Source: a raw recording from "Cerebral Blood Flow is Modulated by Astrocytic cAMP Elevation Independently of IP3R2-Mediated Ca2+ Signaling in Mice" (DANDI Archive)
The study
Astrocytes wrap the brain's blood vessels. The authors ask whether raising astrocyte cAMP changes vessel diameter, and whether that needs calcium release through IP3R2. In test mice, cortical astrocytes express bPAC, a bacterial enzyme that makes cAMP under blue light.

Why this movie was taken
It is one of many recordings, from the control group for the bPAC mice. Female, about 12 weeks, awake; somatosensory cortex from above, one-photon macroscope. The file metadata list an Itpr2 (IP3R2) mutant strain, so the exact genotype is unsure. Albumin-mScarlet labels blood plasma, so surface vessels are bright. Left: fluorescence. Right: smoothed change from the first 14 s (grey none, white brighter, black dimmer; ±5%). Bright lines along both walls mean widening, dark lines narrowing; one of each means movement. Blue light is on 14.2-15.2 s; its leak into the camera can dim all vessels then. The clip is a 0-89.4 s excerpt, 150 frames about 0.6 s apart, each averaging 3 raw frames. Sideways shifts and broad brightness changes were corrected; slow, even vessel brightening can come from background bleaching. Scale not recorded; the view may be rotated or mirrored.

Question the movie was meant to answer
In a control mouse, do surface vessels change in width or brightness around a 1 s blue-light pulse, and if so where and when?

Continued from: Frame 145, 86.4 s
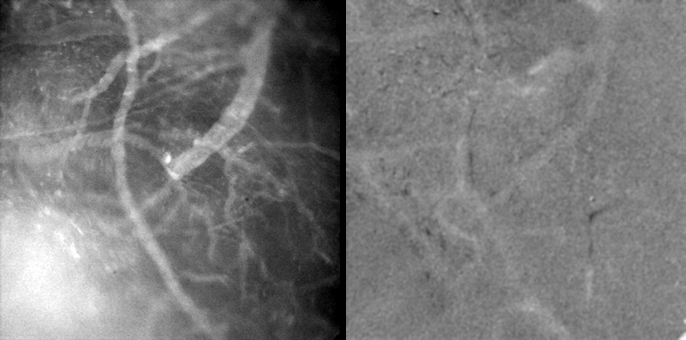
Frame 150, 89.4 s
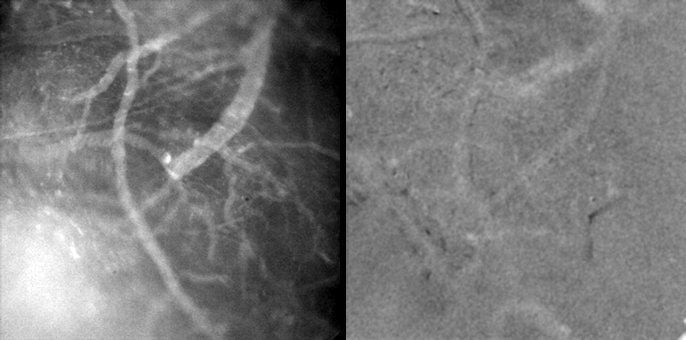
Another, weaker plasma-rich wave passes along the tributary. It brightens mainly up to its crossing with the putative artery at 87.0 s, reaches nearly to the trunk's tip by 87.6 s and fades first at its far end by 88.2 s, consistent with flow toward the trunk. The trunk does brighten at 88.2-88.8 s, but on the side away from the artery, while the artery-facing side that carries the tributary's stream stays near baseline. That brightness therefore probably comes from another input. Branches higher up also stay bright as far as the trunk, so converging inputs still favour a draining vein.

The putative artery stays slightly displaced, its paired bright and dark walls weakening by 88.8-89.4 s. A distant vessel joining its upper course shows a similar pair at 87.6 s, which fits shared tissue movement rather than narrowing. In the fine network, the fork stays dark and red-cell-rich, while the far end of its branch loses its brightness.

By the end, 74 s after the light, this control shows no sustained arterial dilation or constriction. The roughly 9% widening after the pulse was matched by the longer, unprompted one of about 10% at 79.8 s, so a specific light effect remains unproven in this single trial.

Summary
Pial arteries set blood supply through smooth-muscle tone, and veins drain it. Albumin-mScarlet labels plasma, so a vessel's brightness falls where red cells crowd its lumen. The putative artery fluctuated around a stable calibre. It changed its bend during the light (15.0 s), then widened briefly from about 15.6 s, by some 9% at 17.4 s, and was nearly back by 19.2-19.8 s. Smaller widenings of roughly 4-5% with displacement came at 1.8-2.4, 47.4 and 73.2 s. Its broadest widening, about 10%, came at 79.8 s without light. It grew from 76.8 s, was half gone by 81.6 s and over by about 83 s.

The probable veins mainly changed brightness. Plasma-rich blood from a tributary kept to the artery-facing side of the trunk, while the trunk's other side followed a different input. The tributary dimmed, probably with more red cells, about 0.6 s after the artery widened. The small branch in the fine network swung between plasma-rich and red-cell-rich states before the light and until about 82 s, then stayed dark; uneven red-cell splitting at its junction is likely. Vessel types are inferred, and slow trunk brightening may include bleaching.

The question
Partly answered. Around the pulse, the putative artery moved (15.0 s), then widened along its upper and middle course, most at 17.4 s and above half of its peak for about 1.5 s. By 19.8 s only remnants remained, and no sustained dilation or constriction followed. The trunk's dimming during the pulse was probably light leak, since it ended with the light. The small branch brightened from 14.4 s, but similar swings began at 4.2, 35.4, 48.6 and 75.0 s. The widening at 79.8 s shows the artery needs no light to dilate, yet the one after the pulse was larger than any other before 76 s, so a light or startle effect remains possible. Light delivered to the brain can reach the retina and alter behaviour, though red light more than blue (PMC4686123). A second recording from this mouse showed no comparable widening after the pulse in the vessels measured, only a spontaneous one near 44 s, which weakens a reliable light effect. One trial of uncertain genotype cannot exclude it.

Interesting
1. The tributary darkened whenever the artery widened clearly (2.4, 16.8-19.2 and 79.8-81.0 s), about 0.6 s later (correlation -0.62 over the clip). More arterial inflow may bring more red cells, or change how they divide between veins. I am confident of the link in time, less of its cause. Labelling red cells and measuring velocity with two-photon line scans would test this.

2. The small branch brightened as its feeding limb brightened and as the joining segment darkened, the dark patch then moving away along a side arm (4.2-5.4 and 35.4-37.2 s). Red cells may split unevenly at the junction, or stall. The order is clear in these episodes, but the mechanism is a guess. Fast imaging of labelled red cells at the junction would distinguish a shifting split from stalling.

3. The unprompted widening at 76.8-81.6 s followed an abrupt displacement at 73.2-73.8 s. Movement or arousal might drive both: locomotion dilates arteries in this cortex, but spontaneous fluctuations persist when neural activity is suppressed (PMC7556878). I have high confidence in the widening and low confidence in the link. Pupil, whisker and locomotion recordings with direct diameter measurements, over many trials with and without light, would test it.

